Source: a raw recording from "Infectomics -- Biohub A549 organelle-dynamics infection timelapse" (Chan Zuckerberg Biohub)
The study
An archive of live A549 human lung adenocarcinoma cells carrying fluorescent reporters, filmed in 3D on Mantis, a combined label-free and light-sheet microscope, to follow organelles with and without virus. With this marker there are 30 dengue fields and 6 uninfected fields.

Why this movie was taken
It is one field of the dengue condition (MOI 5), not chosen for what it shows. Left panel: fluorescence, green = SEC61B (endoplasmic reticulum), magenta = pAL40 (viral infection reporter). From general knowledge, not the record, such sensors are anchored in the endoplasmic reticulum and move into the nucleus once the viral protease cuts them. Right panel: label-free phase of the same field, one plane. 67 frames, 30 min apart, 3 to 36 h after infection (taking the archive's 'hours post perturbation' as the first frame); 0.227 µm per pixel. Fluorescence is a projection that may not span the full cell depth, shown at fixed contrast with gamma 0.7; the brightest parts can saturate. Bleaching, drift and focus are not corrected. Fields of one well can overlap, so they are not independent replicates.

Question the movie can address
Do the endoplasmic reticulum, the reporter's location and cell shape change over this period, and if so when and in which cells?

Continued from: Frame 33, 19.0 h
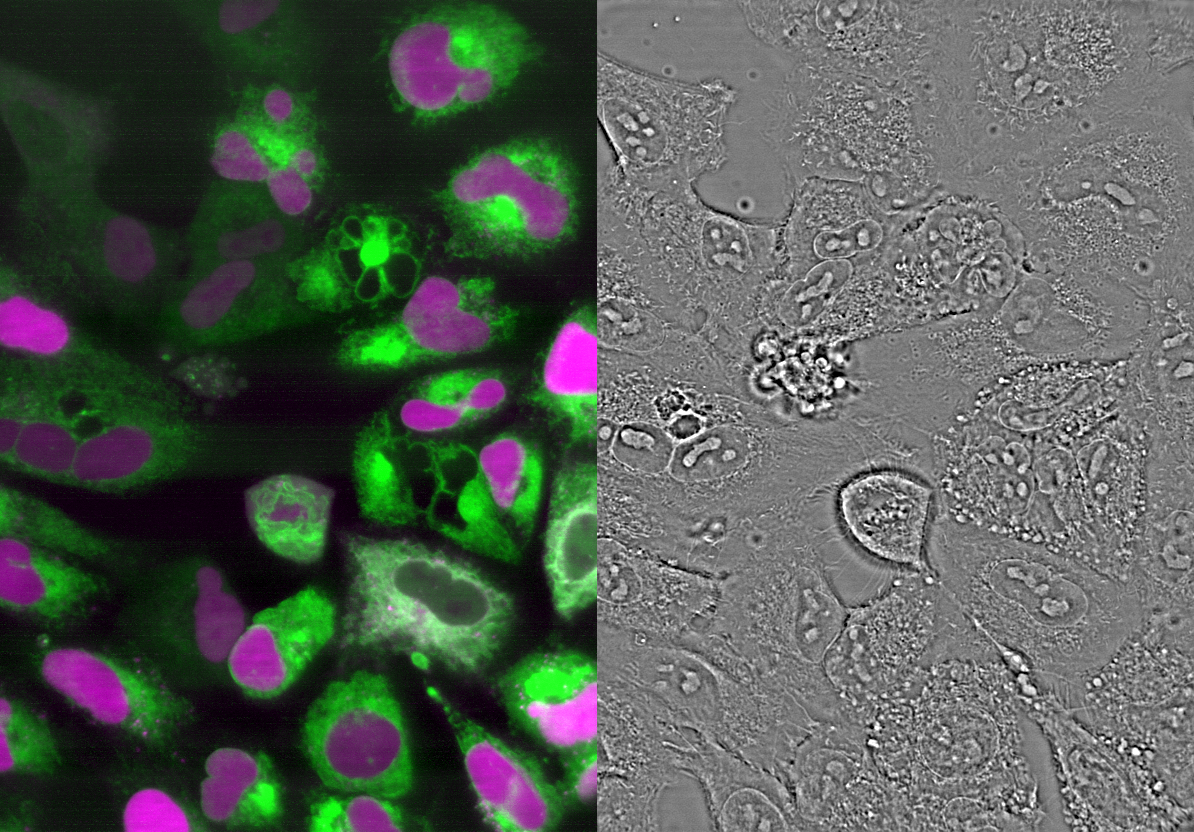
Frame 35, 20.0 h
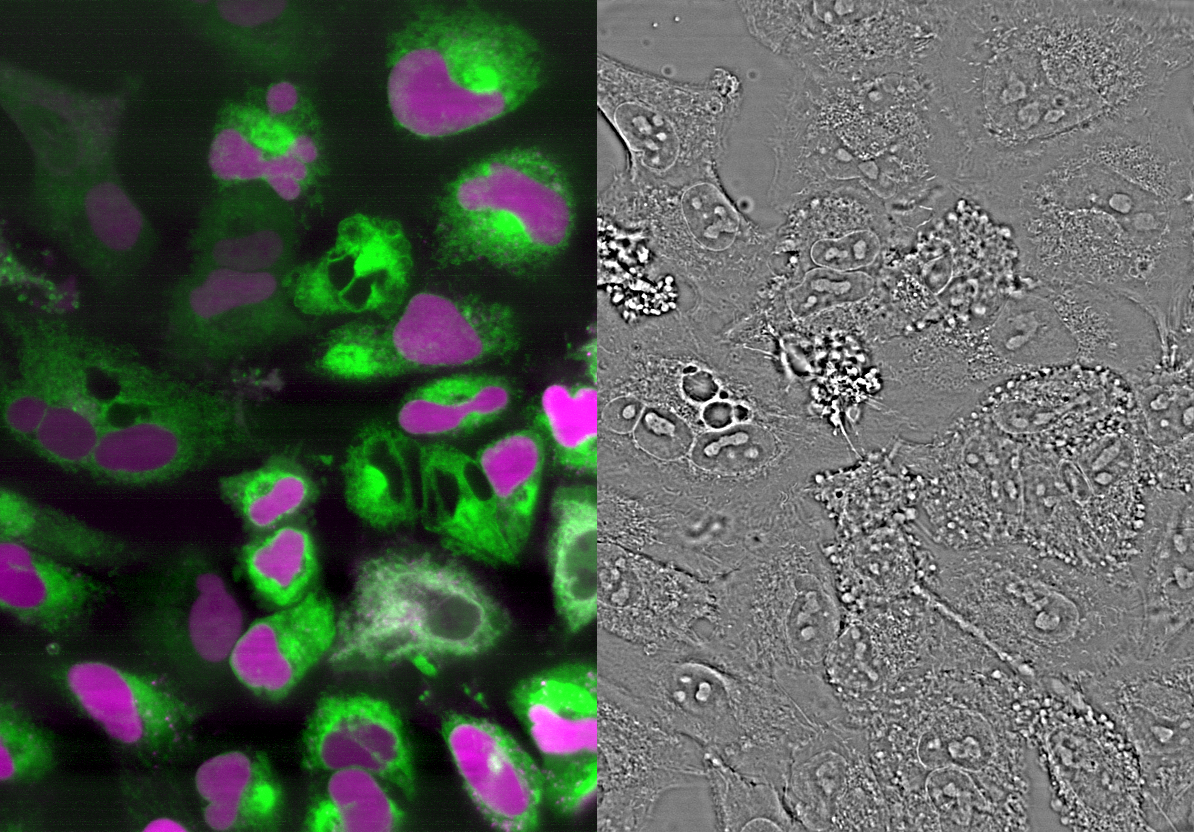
Cell fates diverge: one reporter-positive cell divides while another probably dies. The spindle cell completes mitosis. By 19.5 h, two small daughters have SEC61B shells around weak pAL40, and by 20 h their nuclei have refilled, so re-import takes roughly half an hour, as in the earlier divisions. At the left edge, a cell with one of the strongest nuclear pAL40 signals loses it by 19.5 h. A blebbed, ER-speckled mass lies just above, which fits apoptosis with reporter leakage, though the field edge hides part of it. Two such deaths make a link to infection worth testing, but strong nuclear reporter alone does not dictate death.

The granular cell's petals collapse and its blebbing spreads, again without pAL40. Nucleolus-like bodies within them at 19 h make nuclear lobes likelier than vacuoles.

The large pale cell keeps pAL40 on ER, which now covers part of its nucleus, and a second pale cell at the right edge does the same. Vacuole-like bodies swell in the multilobed cell while its nuclei remain intact.

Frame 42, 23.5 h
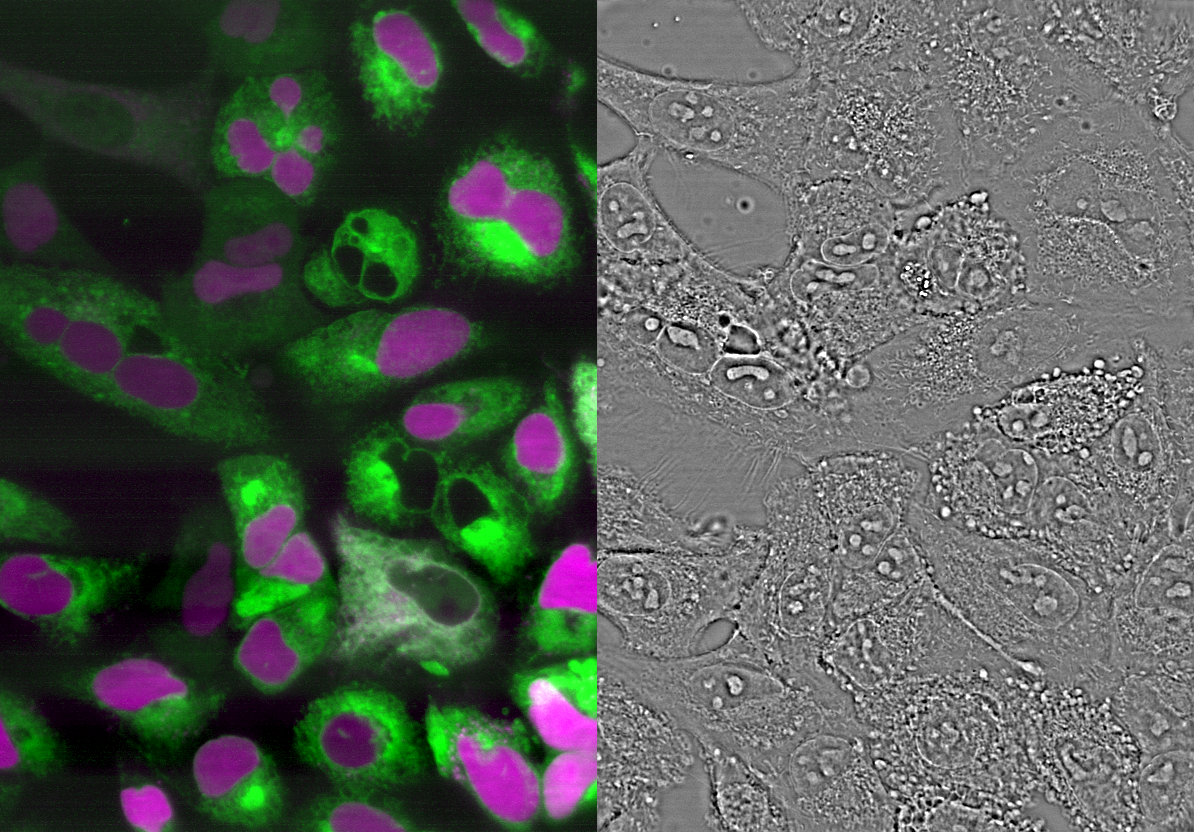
Protease-type reporter localisation, cell division and ER compaction now run side by side. The spindle cell's daughters spread until they touch, and by 22 h their ER has gathered into dense masses facing away from each other, while both nuclei stay filled with pAL40. Recent division probably contributes. The central daughters build similar masses, but they and the mother they came from showed no pAL40 even in the cytoplasm, so they cannot show whether compaction occurs without infection.

The upper right cell enters mitosis: SEC61B covers its nuclear area at 22.5 h as pAL40 drops, it contracts by 23 h, and two daughters with refilled nuclei are present by 23.5 h. Nearby, two pAL40-filled nuclei become more deeply lobed around dense ER, perhaps shaped by the cytoskeleton.

The large pale cell still holds pAL40 on an open, spread ER, and a faint cell at the upper left also keeps a dark nucleus, so nuclear reporter is not simply a matter of time. Reporter-bearing cells that have not released it are the fairer comparison for ER shape. The multilobed cell's vacuole-like bodies shrink, making that swelling reversible. The granular cell also rounds its compartments and loses many blebs, weakening my reading that it was failing.

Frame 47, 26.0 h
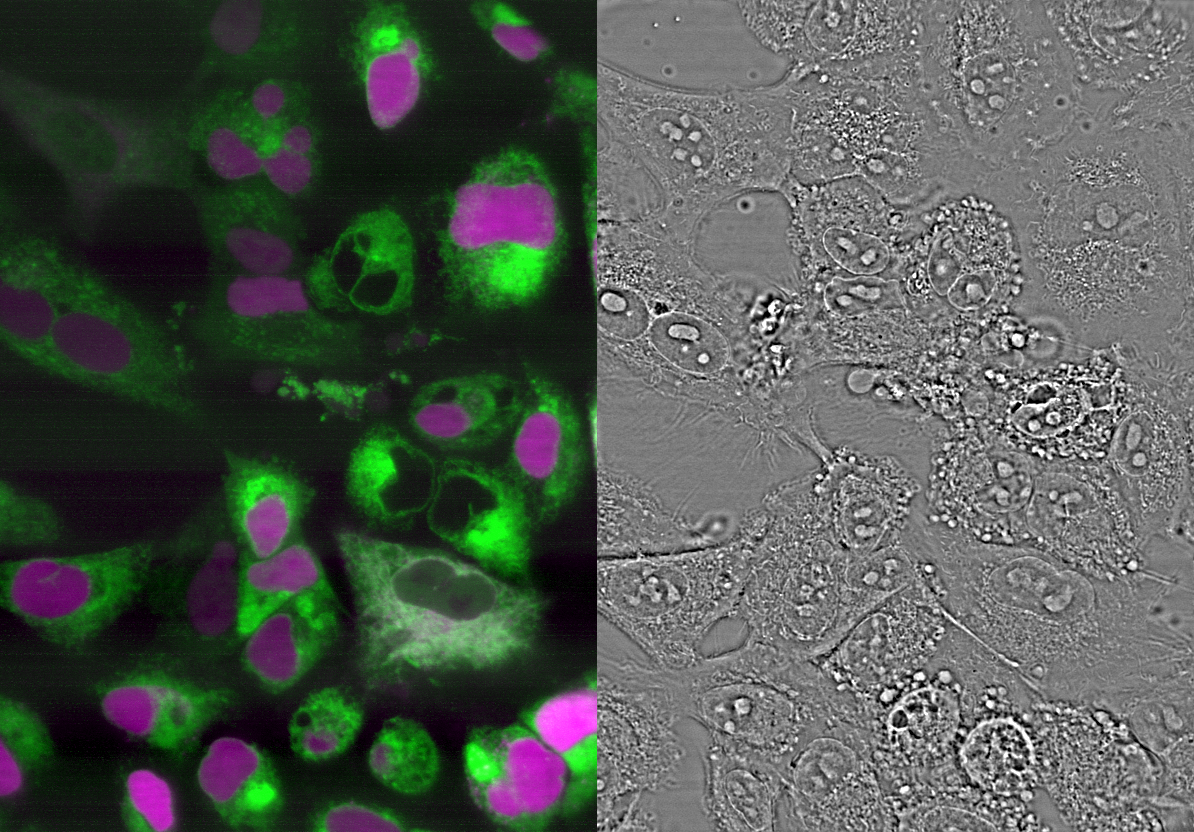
Apoptosis now removes a pAL40-filled cell in clear steps. The cell just below the granular cell keeps a broad nucleus at 24 h, then contracts and blebs at 24.5 h as that nucleus shrinks. By 25 h it has broken into ER-bearing fragments with little reporter. Speed and fragmentation fit apoptosis, but not necessarily dengue as its cause.

A lower cell instead divides: SEC61B strands enter its pAL40-positive nucleus at 24.5 h, it rounds and loses nuclear reporter at 25 h, and two small daughters appear by 26 h. One already has weak nuclear pAL40, as re-import resumes.

The reporter-positive cell above the central daughters develops rounded, ER-poor spaces, probably vacuoles, and becomes granular in phase; stress is plausible. The upper right nucleus merges its two lobes into a broad band, so deep lobing is reversible. The large pale cell's nucleus also changes lobing, yet its pAL40 remains mainly on ER. In the granular cell, two large nucleolus-bearing compartments support survival with a lobed or divided nucleus.

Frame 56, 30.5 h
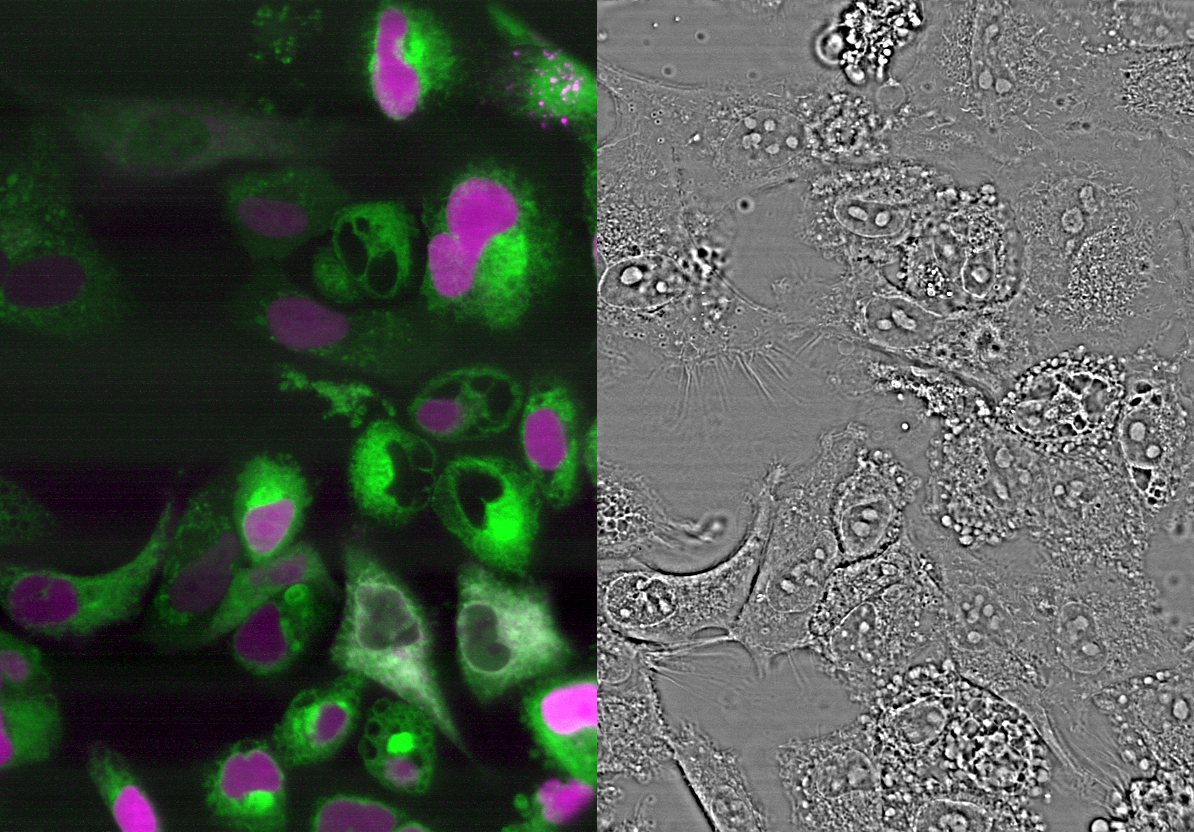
The large pale cell divides and supplies the best internal control so far. It keeps pAL40 on ER through 28 h, is pinching in two at 29 h, and by 30 h has two spread daughters whose SEC61B-rimmed nuclei stay comparatively dark. Envelope breakdown alone therefore does not load nuclei with reporter, which weakens the mitotic-mixing explanation I gave for earlier daughters. Uncleaved pAL40 probably stays membrane-anchored through division, while cells that re-import it carry a released form; viral protease is the likely but unproven cause.

The upper-cluster cell with several pAL40-filled nuclear lobes instead dies by 27 h, losing nuclear reporter and leaving blebs and SEC61B fragments, consistent with apoptosis.

ER-poor, probably vacuolar spaces enlarge in the reporter-positive cell above the central daughters, and similar spaces appear beside its right-hand neighbour's nucleus. The newer lower daughters also vacuolate, one around a compact ER mass, yet both show nuclear pAL40. Infection or general stress could drive this. The upper right nucleus becomes two-lobed again, so its shape remains dynamic.

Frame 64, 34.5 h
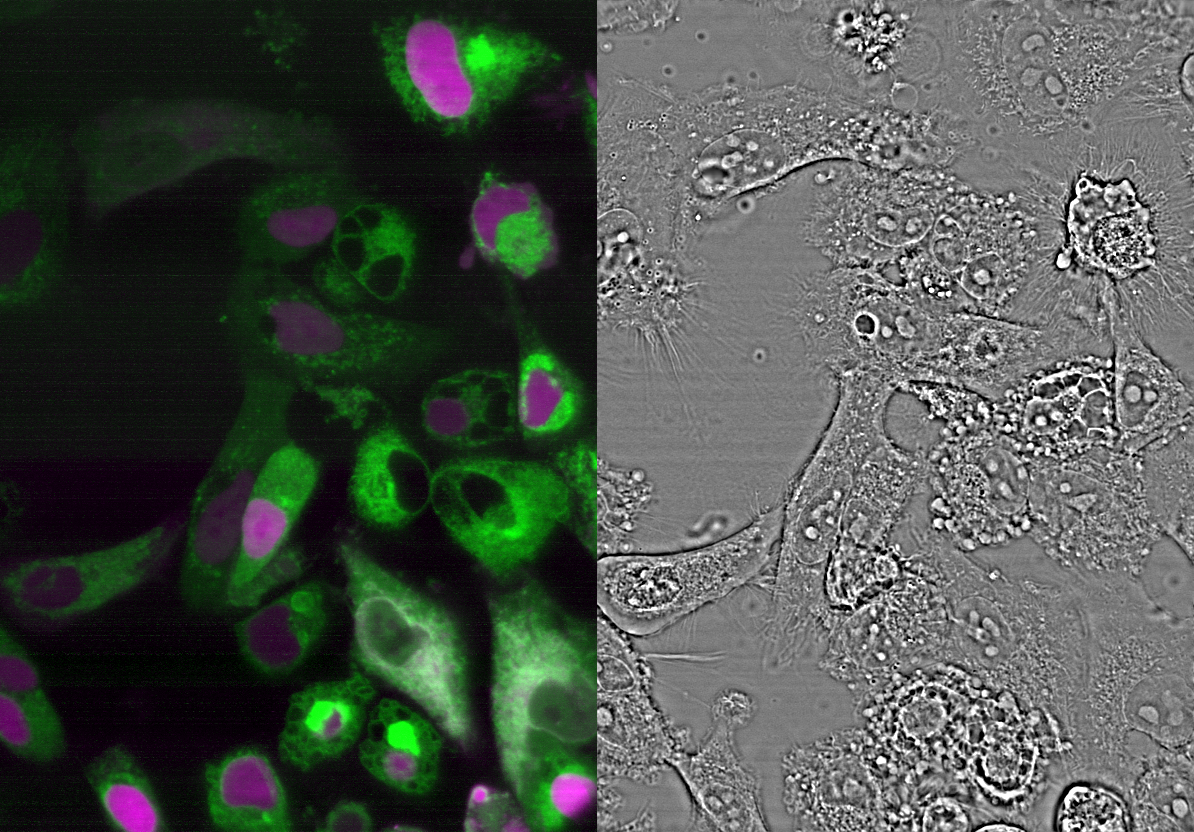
ER remodelling and cell fate now separate even between sisters. One of the spindle cell's two daughters fails: its nuclear pAL40 fades from about 32 h and is nearly gone by 33 h, its ER thins to a pale patch, and phase shows a shrunken, granular body there. Slow loss without an obvious fragmentation step suggests degeneration or leakage rather than classic apoptosis. The other daughter elongates, keeps a filled nucleus and disperses its dense ER mass.

In the left of the two newer lower daughters, vacuole-like spaces multiply from 32.5 h into a honeycomb, SEC61B condenses into a dense mass, and the pAL40-positive nucleus shrinks as it is squeezed, matching its sister's earlier state. Virus-driven ER stress would fit, but a defect inherited from their shared mother is equally possible. The central daughters loosen their ER masses as they spread, yet without reporter they are not an uninfected comparison.

The big right-hand cell merges its nuclear lobes by 32 h, then contracts abruptly at 34.5 h onto retraction fibres. Its nucleus remains distinct from ER and blebs carry pAL40, so early apoptosis is likelier than mitosis. A lower right-edge cell had already fragmented by 31 h.

The large pale cell's daughters keep pAL40 on ER and comparatively dark nuclei more than four hours after division, strengthening that control.

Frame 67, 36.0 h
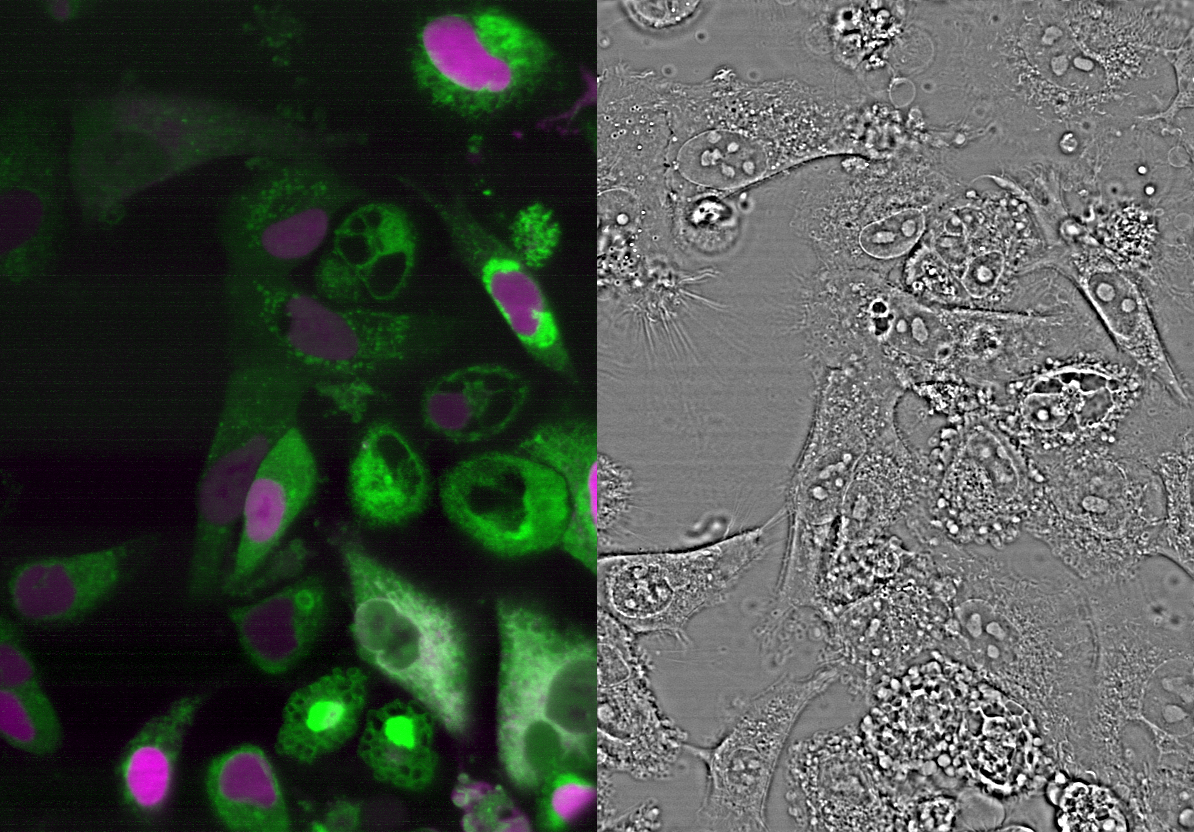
The large right-hand cell dies, confirming that its contraction at 34.5 h was terminal. Within half an hour its nuclear pAL40 falls to a faint ghost and SEC61B breaks into a speckled clump, while pale, swollen blebs appear in phase. Abrupt loss of soluble reporter suggests membrane rupture following apoptosis, though primary lysis is possible. At the bottom edge, the remnant of the cell that fragmented by 31 h breaks up further by 36 h, losing its last bright pAL40 body; this is not a new death. The strongly reporter-positive neighbour elongates beside the first remnant with its nucleus still filled.

In the newer lower daughters, ER honeycombs persist around dense SEC61B masses. Nuclear pAL40 drops in the left one by 35.5 h and in the right by 36 h, through leakage, nuclear collapse or ER overlying it.

The central daughters, which carry no reporter, change too: the smaller one rounds, fringed with round bodies, and the other holds its ER as a broad ring. Their infection state is unknown. The large pale daughters still hold pAL40 on an open ER with dark nuclei. Within this field reporter release and death remain separable at 36 h, since many filled nuclei sit in intact cells, and no cause of death can be assigned to dengue.

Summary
These A549 cells keep their ER as a network continuous with the nuclear envelope, so SEC61B shows both organelle layout and nuclear state. pAL40 should stay on ER membrane until dengue protease frees it for nuclear import. At 3 h it was mostly cytoplasmic and punctate. Divisions dominated ER change from 4.5 to 8.5 h, as envelopes broke down and re-formed around daughter nuclei. Nuclear pAL40 began rising at 7–8.5 h in at least two attached cells that did not round then, filled roughly ten nuclei by 10 h and nearly twenty by 12.5 h, and was still rising at 14 h. Those cells could still divide, losing nuclear pAL40 at envelope breakdown and refilling within about half an hour (15.5–20 h). Cell death, mostly apoptosis-like, removed several reporter-positive cells from 19 h onward, including one daughter of the cell that filled first, whose nuclear signal faded at 32–33 h. One large pale cell kept pAL40 on ER through division at 29 h and in its daughters to 36 h. Late on, two sister daughters vacuolated around dense ER masses (27–36 h).

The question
The movie answers much of it. Reporter location clearly changes: mainly cytoplasmic at 3 h, rising from 7–8.5 h, and nuclear in most reporter-carrying cells by 12.5–14 h. That timing fits dengue protease: a similar ER-anchored reporter entered nuclei from about 8 h, with half-maximum near 14 h (PMC9640912). Another dengue well (D3) shows the same rise over the same hours, whereas an uninfected field (C2) and a well labelled dengue but doubtful (D2) keep nuclei dark to 36 h although their cells divide. Row C is an imperfect comparison, since a row C dengue field (C4) also stays dark. ER and shape change clearly, at 4.5–8.5 h mostly through mitosis and crawling; dense masses beside nuclei, vacuolation and honeycombed ER (from about 14, 24.5 and 29 h) and deaths (19–36 h) affect particular cells. What remains unanswered is whether virus causes these later changes. There is no independent viral marker, and the compacting central daughters carry no pAL40, so their infection state is unknown.

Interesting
1. Mitosis does not by itself load nuclei. The pale cell's daughters kept pAL40 on ER, with nuclei at about a third of the ER signal before and after division, whereas reporter-positive daughters refilled quickly. Two other cells, one at the right edge and a faint one at the upper left, also kept dark nuclei while followed. This could distinguish anchored from released reporter, and hence uninfected or resistant cells, and I am confident of the contrast. Test with a protease-dead reporter, a protease inhibitor and blots for cleavage.

2. The honeycombed sisters developed similar vacuoles and dense ER masses, the left one later, while the pale cells with uncleaved reporter kept an open ER. They may share an inherited viral load or a mitotic defect. The resemblance is clear, the cause uncertain. Test by lineage tracking with viral RNA or NS3 staining, ER-stress reporters and electron microscopy, against uninfected sisters.

3. The bright pAL40 puncta of 3–7 h became scarce by 20 h. They also fall in the doubtful well D2, where reporter never moves to nuclei, though less steeply (about threefold over the movie against about tenfold here). Bleaching or ordinary turnover therefore probably explains part of the loss, and cleavage of the supply perhaps the rest; confidence is low. Test with a lysosome marker, lysosomal inhibition and matched imaging of uninfected cells.

